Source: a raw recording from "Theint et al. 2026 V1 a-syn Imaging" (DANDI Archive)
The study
Lewy body dementias involve alpha-synuclein aggregates in cortical neurons and impaired visual perception. Thy1-jRGECO1a mice were injected in primary visual cortex (V1) with alpha-synuclein pre-formed fibrils, which seed aggregates, or a control solution, then imaged awake through a cranial window over the following months.

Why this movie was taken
It is one of many recordings of spontaneous or grating-evoked activity. This awake, head-fixed mouse faced a black screen 4 months after injection; which injection it got is not stated. Two-photon imaging of upper-layer V1 shows jRGECO1a, a red calcium indicator that brightens in neurons and their processes when they fire; it does not report aggregates. Left: fluorescence. Right: same field, dF/F against each pixel's 30th percentile in the clip, black 0% to white +60%; faint flickering grain is photon noise. Pixels are 1.1 µm, each panel about 0.4 mm across. The excerpt runs 0-59.6 s in 150 frames, 0.4 s apart, each averaging four raw frames (10 Hz). Frames were rigidly aligned (largest shift 10 raw pixels); motion in depth remains and bleaching is uncorrected. The view may be rotated or mirrored.

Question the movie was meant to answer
What spontaneous activity do V1 neurons show without a visual stimulus, and does it differ between fibril-injected and control mice?

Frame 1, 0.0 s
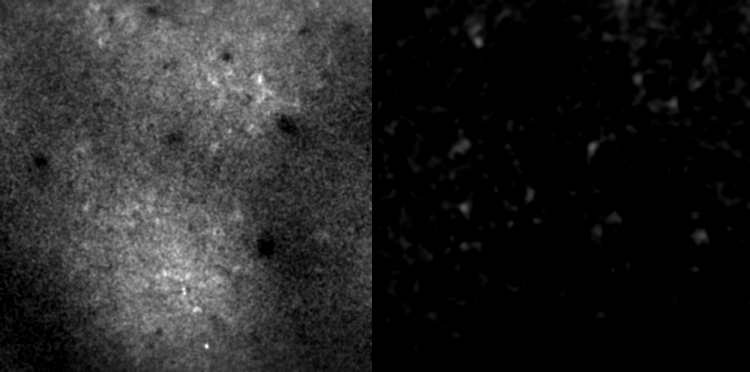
Upper-layer V1 is a dense felt of pyramidal neurons, their dendrites and incoming axons, with inhibitory neurons holding recurrent excitation in check. When a neuron fires, voltage-gated channels admit calcium, which jRGECO1a binds and reports as a brightening. In V1 of anesthetized Thy1-jRGECO1a mice that signal halves in about 0.1-0.2 s once firing stops (PMC6181368), so one 0.4 s frame blurs several spikes, while brightness lasting several frames usually means continued firing. Thy1 drives the indicator mainly in glutamatergic pyramidal neurons (PMC6181368), and their intermingled processes probably supply most of the diffuse glow here, with few cell bodies standing out. The round dark gaps are probably blood vessels crossing the plane, which contain no indicator. The few intense specks may be bright processes or indicator trapped in lysosomes, as jRGECO1a is known to do (PMC4846379); they cannot be read as alpha-synuclein.

With only a black screen ahead, activity should come largely from recurrent, thalamic and brain-state inputs, arousal and movement included. The experiment asks whether seeded aggregates alter that balance, which one mouse of undisclosed treatment cannot settle.

At this moment the network is near its quiet baseline: most of the tissue shows no rise, and only scattered, dim patches, a few of them roughly soma-sized, exceed it. These may be weakly active cells or calcium decaying from earlier firing; one frame cannot separate them from noise or slight depth motion.

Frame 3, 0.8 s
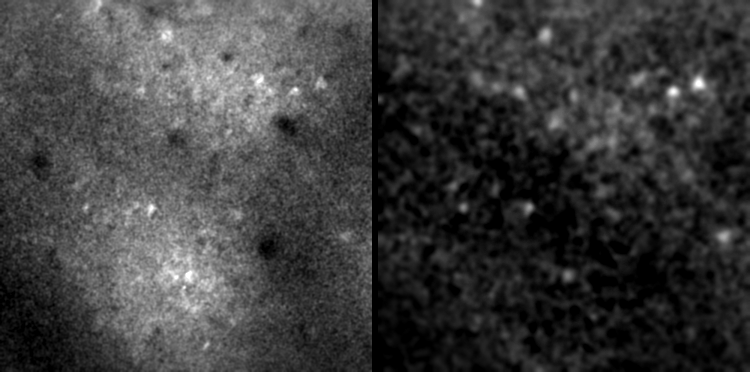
The local network leaves its quiet baseline, or appears to: within 0.8 s a diffuse rise spreads through the neuropil, strongest in the part of the field around the upper bright patch, and several roughly soma-sized spots stand out from it. One of two neighbouring spots was already brightening at 0.4 s and is stronger now, as expected if a neuron fired a short burst and calcium built up on jRGECO1a. A broader rise would fit shared input to many dendrites and axons, perhaps from an arousal or movement-related change in drive.

The mouse has probably also moved, however. Intense specks that were steady at first have dimmed or changed shape, and the frame needed a visible alignment shift, so the imaged plane may have moved slightly in depth. Some apparent activations could therefore be cells coming into focus, and the spot that vanished after 0.4 s could have left it. The synchrony remains provisional until signals decay with the plane stable.

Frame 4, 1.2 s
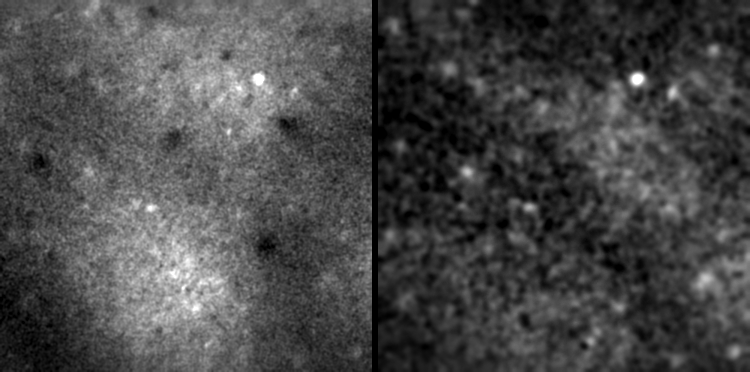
One neuron in the upper bright patch probably fires a burst: a small speck at 0.8 s becomes a compact, roughly soma-sized disc by 1.2 s, far brighter than anything around it. A soma loading with calcium over several spikes would do this, but the cell could also have moved into the imaged plane.

That caution matters because the tissue is displaced in depth: a fixed bright speck near the bottom of the field has lost about half its starting brightness, which neuronal calcium should not cause. The two neighbouring spots have meanwhile faded, one gone and the other dimmer. Calcium signals in Thy1-jRGECO1a V1 neurons can halve in under 0.2 s (PMC6181368), so their disappearance within 0.4 s fits the end of a short burst as well as movement out of the plane. The vessel gaps stay put, but vessels running vertically would look alike at neighbouring depths.

The diffuse rise has strengthened beside and below the upper patch and now reaches the lower field. Shared drive to dendrites and axons, perhaps arousal-related, could spread it, but so could the changing plane.

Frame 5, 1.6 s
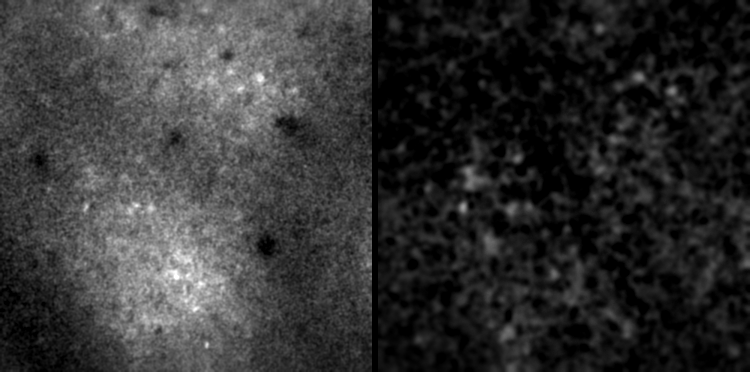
The shared drive probably ends: the neuropil rise falls from about 14-18% above baseline to 5-8% within 0.4 s, in the upper and lower fields alike. Calcium signals in Thy1-jRGECO1a V1 neurons halve in under 0.2 s (PMC6181368), so pumps and exchangers clearing dendrites and axons could produce the whole fall without leaving a long tail.

The upper patch's compact disc shrinks to a dimmer speck in the same place, as a soma would when its burst stops. This fits the burst reading, although a bright structure crossing the plane remains possible.

The tissue has not returned to its first position. The fixed speck near the bottom is still about a quarter dimmer than at the start, and the fine texture keeps the pattern it took at 0.8 s. A simple return in depth therefore does not explain the fall, though residual movement may add to it.

A roughly soma-sized spot in the left-middle field persists from 1.2 s, though dimmer and more irregular. It is a candidate for real activity, not yet a confirmed cell.

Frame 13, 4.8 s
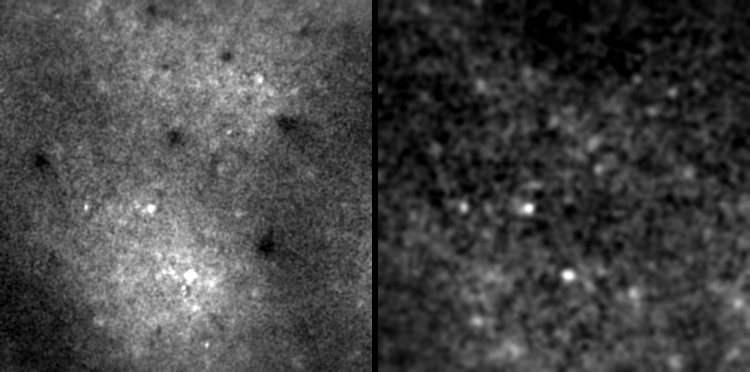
Shared drive to the neuropil waxes and wanes here instead of forming one event: the signal is near baseline at 2.0 s, about 15% up in the lower field by 2.4-2.8 s, down to about 5% by 4.0 s, and raised again over most of the tissue at 4.8 s, by 21% below but only 9% above. Unevenly distributed input to dendrites and axons could do this. Depth displacement probably contributes until about 2.8 s, while the fixed bottom speck remains dimmed by about a third. From 3.2 s that speck has recovered and the fine texture is steady, so the later fall and rise are more likely neural.

Several cells probably fire briefly. Two spots at lower left flare at 3.2 s and have largely faded by 3.6 s, and two upper cells, one in the upper patch and one beyond its right edge, brighten together at 4.4 s. At 4.8 s a cell at the lower patch's margin and another within it become intense within 0.4 s. The margin cell has risen and faded in the same place before, as repeated short bursts would do with so fast an indicator. The left-middle candidate was gone by 2.0 s.

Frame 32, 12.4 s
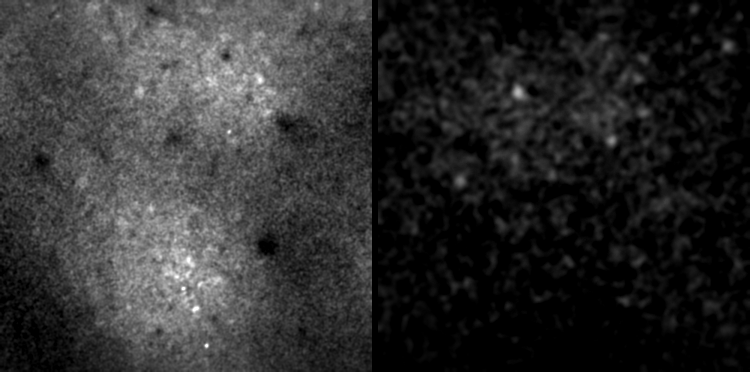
The network stays driven for about 7 s while individual neurons fire in turn. Neuropil signal in the lower field holds 13-29% above baseline from 4.8 to 12.0 s, strongest at 7.2 s. The upper field falls back almost to baseline at 7.6-8.0 s, joins fully by 11.2 s, and the whole tissue drops to 1-6% at 12.4 s. Sustained but uneven shared excitation of dendrites and axons fits this. The fine texture also drifts around 5-6 s and changes abruptly at 11.2 s, so slow depth motion may shape which cells and regions are seen.

Different soma-sized spots light up over this background. A lower-right cell peaks at 6.0 s and fades in place over 0.8 s, one at lower left flares at 7.2 s, and one in the left-middle field is bright at 10.0-10.4 s. The upper-patch cell fires again at 9.6-10.4 s, at the site of the 1.2 s disc. A mid-right cell flickers, bright at 7.2 s and again at 9.2 s, and is mostly faded by 9.6 s. The upper-left cell, bright at 11.2 s, weakens in place but persists to 12.4 s. Because calcium would clear within a few tenths of a second, that cell probably keeps spiking at a falling rate.

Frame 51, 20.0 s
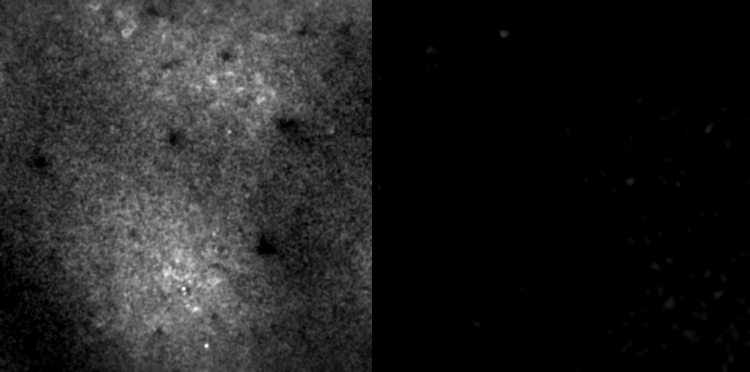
The network goes quiet, is partly recruited again, then pauses. Neuropil signal stays within about 8% of baseline from 13.6 to 16.8 s, while a close pair of spots in mid-field brightens only briefly at 13.6 s. It then rises modestly, first in the upper field (14% there and 7% in the lower field at 18.0 s) and everywhere by 18.8 s, as shared excitatory drive to dendrites and axons could produce.

One neuron near the upper edge gives the clearest sign of firing so far. It flashes at 14.0 s, is faint at 16.0 s and then stays intense from 16.8 to 19.6 s in the same place. Calcium would clear in a few tenths of a second without new spikes, so this neuron probably fires repeatedly for about three seconds, and it starts before the broader rise. At 20.0 s its signal halves and shows a ring, as a soma with an indicator-poor nucleus would. A few other cells brighten at 18.0-18.8 s, so recruitment remains sparse.

The neuropil drops to 4-8% below baseline at 20.0 s. Fixed specks keep their brightness and the vessel gaps keep their width relative to the tissue around them, so a real pause in shared input is likelier than depth motion, though a small shift cannot be excluded.

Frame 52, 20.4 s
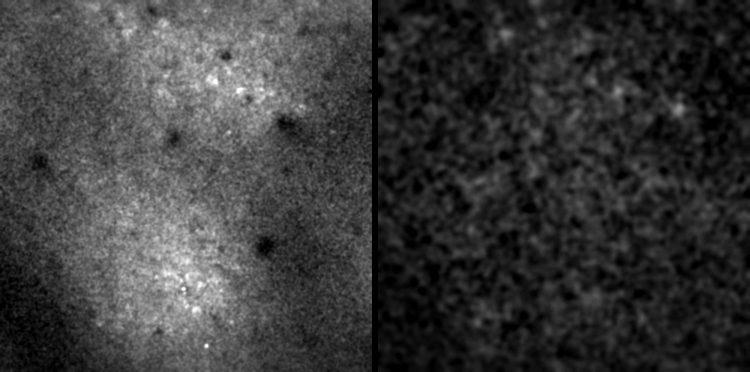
The shared drive returns all at once after a pause shorter than about a second. Within 0.4 s the neuropil jumps from 4-8% below baseline to 9-12% above it throughout the field. The fixed specks keep their brightness, and the vessel gaps keep their size relative to the surrounding tissue, so synchronous input to dendrites and axons explains the jump better than tissue moving back in depth. Each frame averages 0.4 s, so one region could still have led another unseen.

The upper-edge neuron has not followed the network. Its soma keeps only a weak signal in the same place, about a third of its 19.6 s level, and its ring is no longer distinct. Calcium left from its long bout should have largely cleared over 0.8 s, so the remnant probably reflects occasional spikes or the indicator's resting glow.

Two compact spots brighten in and beside the upper patch. They may be neurons starting to fire on the renewed drive, but with one frame and no decay in place they remain candidates.

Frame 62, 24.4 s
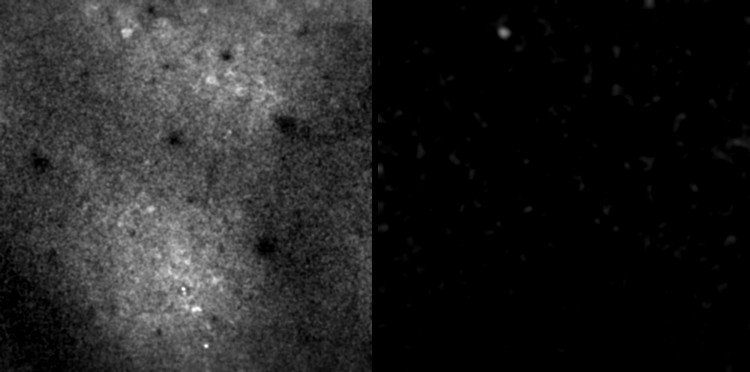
The shared drive holds for about three seconds and then ends, while different neurons fire in turn. Neuropil signal peaks at 20.8 s, 12-19% above baseline and strongest in the upper field, stays at about 9-15% through 23.2 s, steps down through 24.0 s and lies 3-5% below baseline at 24.4 s. The fixed specks and vessel gaps do not change with that end, so dendrites and axons have probably lost input and pumps have cleared their calcium.

The upper-edge neuron is strongly active again at 20.8-21.2 s and stays visible to 22.8 s. One lower-field spot is bright from 21.2 to 21.6 s and gone soon after. The brightest, at lower left at 22.4 s, dims in place at 22.8 s and is lost by 23.2 s. Another near the bottom rises and falls between 23.2 and 24.0 s, and one in the upper patch flashes at 24.0 s and is almost gone in the next frame. These brief events fit short bursts, given how fast jRGECO1a decays in Thy1 mice.

At 24.4 s the upper-edge neuron, faint at 24.0 s, brightens while the neuropil is silent. It has probably started firing again on input of its own.

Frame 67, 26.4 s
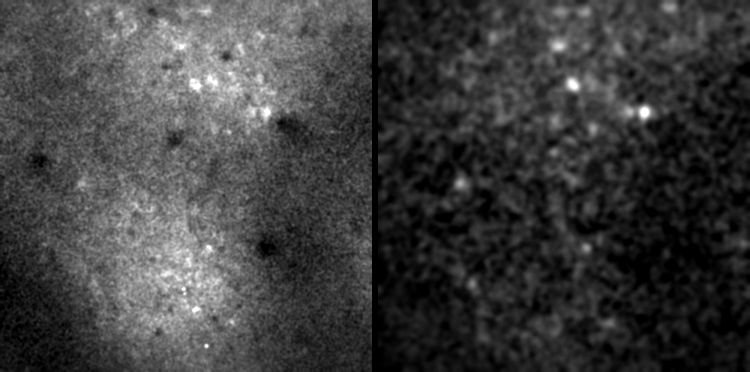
The network is probably recruited again after about a second and a half of quiet. Neuropil stays near or below baseline until 25.6 s, rises faintly at 26.0 s and more strongly at 26.4 s, by 17% in the upper field but only about 10% elsewhere. A graded, regionally biased rise fits shared excitatory input reaching dendrites and axons unevenly.

Two compact spots in the upper patch, one bordering a vessel gap, become intense at 26.4 s, with several dimmer ones elsewhere. Neurons firing together on that input could load calcium this fast, but persistence or decay in place must confirm it.

The upper-edge neuron fires through the quiet spell: its signal dims at 24.8 s, peaks at 25.6 s and fades to a trace over 26.0-26.4 s in the same place. That fall fits the end of a burst, because calcium signals in Thy1-jRGECO1a V1 neurons halve in under 0.2 s (PMC6181368). A slight change in fine texture at 24.8 s may have deepened the dip before it. This neuron falls silent just as the network is recruited, so its input differs from the drive shared by the neuropil.

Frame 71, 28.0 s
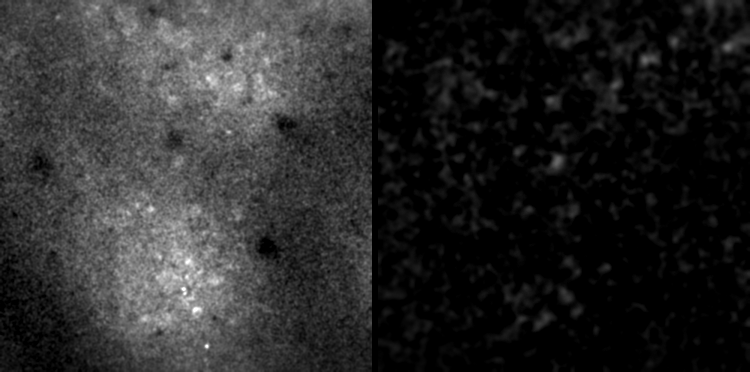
Individual neurons probably fire in sequence while shared excitatory input keeps the wider network active, before the signal abruptly ends. Neuropil stays elevated from 26.4 to 27.6 s and spreads more evenly across the lower field, so many dendrites and axons may share this drive, while only a few soma-sized spots become bright.

These spots behave like calcium. One at the upper-left margin of the lower patch is strong at 26.8 and 27.2 s, then weak at 27.6 s. Another, below and left of the upper patch, peaks at 27.2 s and fades in place, leaving a trace at 28.0 s, as expected when pumps and exchangers clear calcium after a short burst. The two intense spots of 26.4 s drop to about a quarter by 26.8 s. With a half-decay under 0.2 s in Thy1-jRGECO1a mice (PMC6181368), that is what a brief burst would leave, so both probably did fire together.

At 28.0 s neuropil falls within 0.4 s from about 15% above baseline to 1-4%. Steady specks hold their brightness, so input has probably waned, but the fine texture and two vessel gaps begin to change, so the start of a depth shift may add to the drop.

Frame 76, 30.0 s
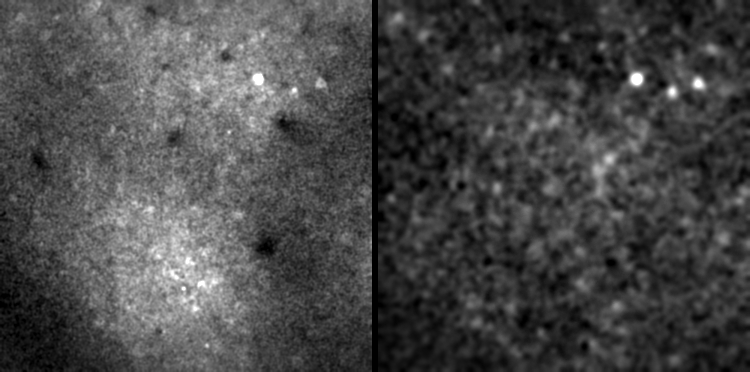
One neuron in the upper patch probably fires for well over a second while its neighbours are quiet. Its soma-sized disc is weak at 28.4 s, bright at 28.8 s, slightly dimmer at 29.2 s, then brightest at 29.6 s and still intense at 30.0 s, always in the same place. This is the site that lit up at 1.2, 4.4 and 9.6-10.4 s, so it is a recurrently active cell. Calcium would clear between frames without new spikes, so repeated firing fits.

Its onset needs caution. At 28.4 s the tissue's fine texture switches and comes to resemble the pattern of the first seconds, so the cell may have been brought better into focus just as it began to fire. Its later changes in brightness occur after that switch and support firing. Surrounding neuropil stays within about 6% of baseline through 29.6 s, which points to selective input or local excitability.

At 30.0 s neuropil jumps by 15-19% nearly everywhere and two compact neighbours light up at the very sites that did so at 0.8 s. The fixed bottom speck dims by about 40% in the same frame, as it did then. Shared excitation may be recruiting this pair, but the same displaced plane has also returned.

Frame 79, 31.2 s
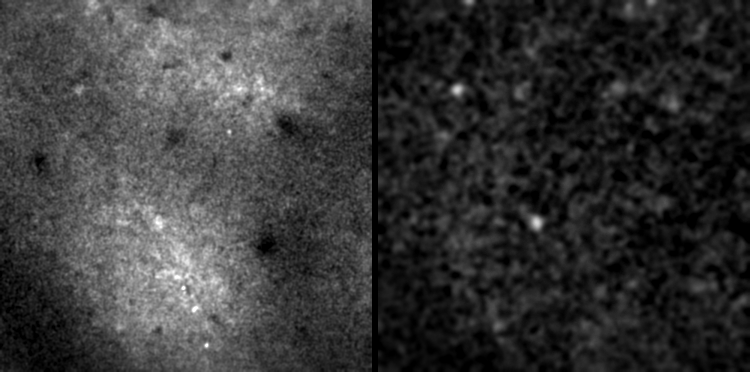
Shared drive recruits many cells at once and then subsides. Neuropil signal is 12-21% above baseline at 30.4 s, strongest in the lower field, and eases through 30.8 s to about 10% at 31.2 s. At 30.4 s many roughly soma-sized spots are bright together across the field, more than in most frames, as broad excitation could produce. The fixed bottom speck is still dimmed by about a fifth, so displacement may expose some of them.

The upper-patch neuron probably slows and stops its burst: its signal falls step by step from 29.6 s, is weak at 30.8 s and is lost by 31.2 s, always in place. Its two neighbours also fade in place, the nearer over about a second and the farther within one or two frames. Either course fits calcium clearance in Thy1-jRGECO1a neurons.

A faint branched strand in mid-field becomes a shorter, brighter segment at 30.4 s, perhaps a dendrite taking up calcium, and is largely gone by 30.8 s. Other cells take turns: one at the lower patch's margin peaks at 30.8 s and is dimmer at 31.2 s, while one at upper left, weak at 30.8 s, strengthens as the neuropil quiets.

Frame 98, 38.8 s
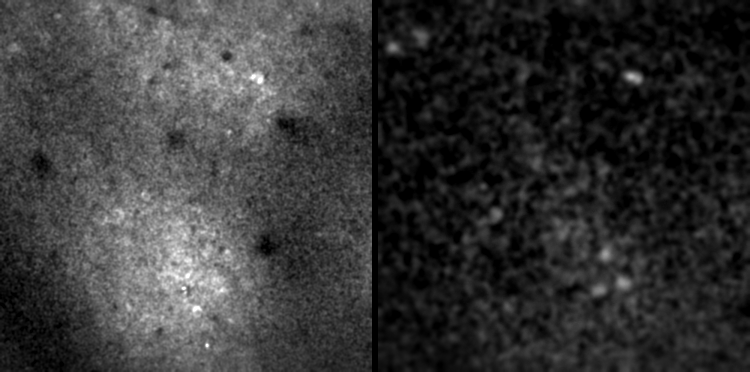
The cell beyond the right edge of the upper patch probably fires for almost two seconds while the network around it is quiet. Its soma-sized spot is bright from 32.0 s, brightest at 33.6 s and nearly gone at 34.0-34.4 s. It sits exactly where the farther neighbour lit up at 30.0 s and an early spot at 0.8 s, so one recurrently active cell is likely. Neuropil is below baseline at 32.8-33.2 s, so selective input or local excitability fits better than a broad surge.

Shared drive then returns for about two and a half seconds. Neuropil rises from 34.8 s, reaches 17% in the lower field at 35.6 s and 13-18% everywhere at 36.8 s, and is back at 1-3% by 37.6 s. One lower-patch cell leads it, bright at 34.8 s, intense at 35.2 s and faded in place by 36.0 s, and other cells flare at 36.8 s. The vessel gaps do not change with the end of the rise, so loss of shared input is the likelier cause.

Weaker neuropil pulses follow at 38.0 and 38.8 s. In the second, mainly in the lower field, a different trio brightens there; these cells remain candidates until they decay.

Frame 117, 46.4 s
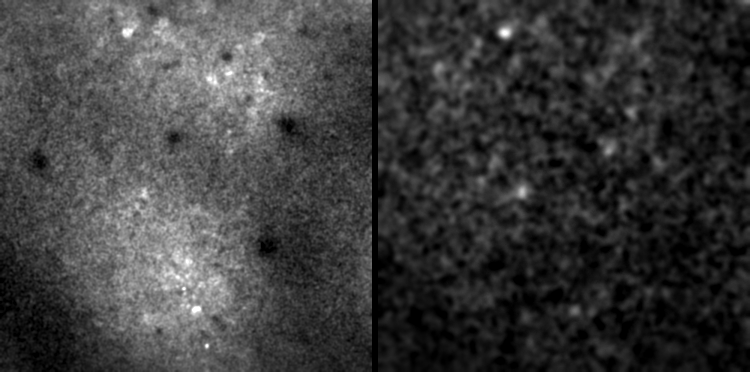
Shared excitatory drive arrives in two short pulses, after which single cells fire against a quiet background until it returns. Neuropil signal is 12-15% above baseline at 40.0-40.4 s, with several spots in the lower patch, and drops to 0-5% by 40.8-41.2 s. A second pulse of 9-12% follows at 42.0 s, again with lower-patch cells, and is gone by 42.8 s. The vessel gaps look similar across the first fall, so a real loss of input to dendrites and axons is likely.

The lower-field trio does not decay clearly in place, so it remains unconfirmed. At the lower patch's upper-left margin, spots appear at 38.8, 40.0, 42.4 and 44.0 s, shifted by about 10 µm, so neighbouring cells firing in turn or one cell moving through the plane both fit.

Neuropil recovers from 44.8 s to 13% in the upper field at 46.4 s. The intense spot near the upper edge at 46.0-46.4 s is the neuron that fired for seconds around 17-26 s, active again at the same site after long silence. Another spot with a short tail, perhaps a soma with its dendrite, is a candidate for a recruited cell.

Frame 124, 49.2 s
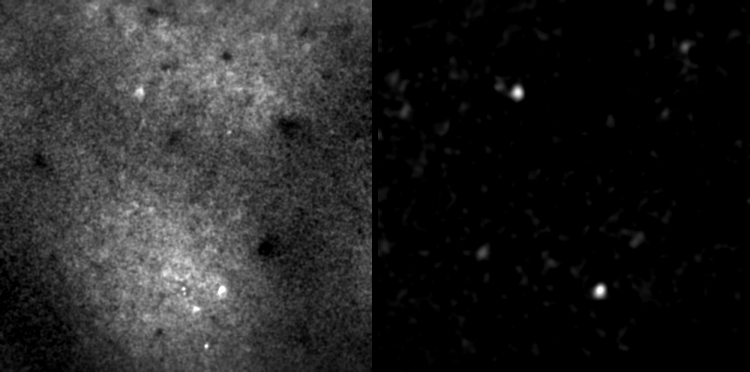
The shared drive ends quickly, and after a weak, incomplete return two cells probably fire against a silent background. Neuropil signal collapses within 0.4 s of 46.4 s, stays low at 47.2 s, then recovers faintly to 4-8% from 47.6 to 48.4 s. The upper-edge neuron dims in place at 46.8 s, is nearly silent at 47.2 s and weakly active again at 47.6-48.0 s. The spot with a tail fades over the same frames, though the tail is not seen again. Both declines are the speed expected of calcium clearing in Thy1-jRGECO1a neurons.

At 48.8 s two compact, roughly soma-sized spots appear together, one left of the upper patch and one in the lower patch, over 200 µm apart. Both sites have been active before, the first at 11.2-12.4 s and the second at 42.0 s, so they are probably real neurons. Both stay intense at 49.2 s while neuropil is about 2% below baseline. Continued spiking, perhaps on selective input, would explain that. The far-left and mid-field vessel gaps blur at 49.2 s, so some displacement occurs, but only after both cells had already brightened. Decay in place would favour firing further.

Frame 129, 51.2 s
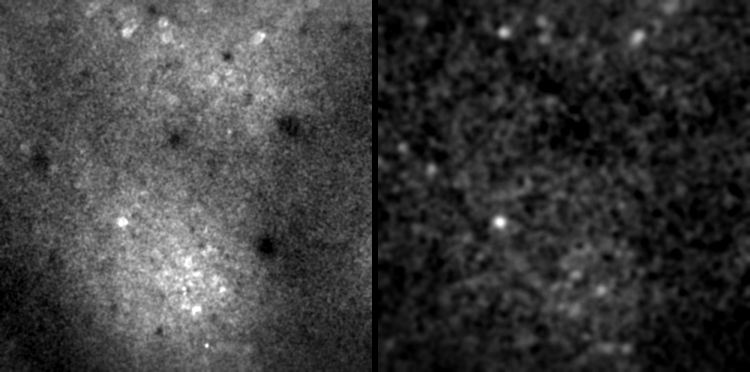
Shared excitatory drive lapses for about two seconds and then returns, recruiting a few cells one after another. The two distant cells from 48.8 s fall to about a third at 49.6 s and are lost by 50.0 s, both in place. Calcium clearing after their bursts would look like this, given a half-decay under 0.2 s in Thy1-jRGECO1a V1 (PMC6181368). Their joint start and end could reflect shared input or coincidence.

Neuropil hovers at baseline at 49.6 s, sinks to 7-11% below it at 50.0 and 50.4 s, then jumps to 6-10% above at 50.8 s and further in the lower patch by 51.2 s. A slow decline in quiet fluorescence of several percent since the start, probably bleaching, exaggerates the depth of this silence. The jump itself leaves the fixed specks almost unchanged, so renewed input to dendrites and axons explains it better than displacement.

One upper-edge cell is bright at 50.8 s and weaker in place at 51.2 s, as calcium clearing after a short burst would be. To its left the long-firing upper-edge neuron strengthens as that cell fades, and a left-middle spot appears intensely at 51.2 s. The earlier lower-patch cell also reappears weakly, probably through renewed spiking.

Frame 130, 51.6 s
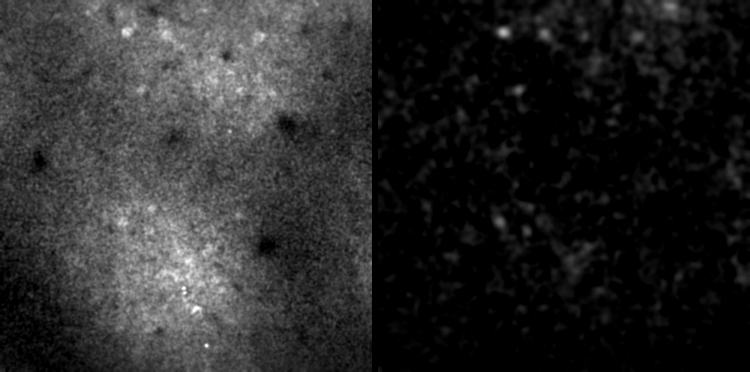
The shared drive lapses again after less than a second, leaving a few upper-field cells active. Neuropil signal falls within 0.4 s from 10-12% to about 1% above baseline in the lower field and 4% in the upper. Fixed specks do not dim and the vessel gaps keep their form, so dendrites and axons have probably lost input, and calcium has had time to clear. A slight change in fine texture leaves room for a small depth shift.

The upper-edge cell that was already fading dims further in the same place, so its stepwise decline fits calcium clearance after a burst. The long-firing neuron to its left stays as bright as before while the surrounding neuropil dims. Without new spikes its calcium signal should have fallen by more than half, so it is probably still spiking. The left-middle cell keeps a little under half its signal in place, as a brief burst would leave. The lower-patch cell dims too, which fits sparse spiking as well as slight defocus.

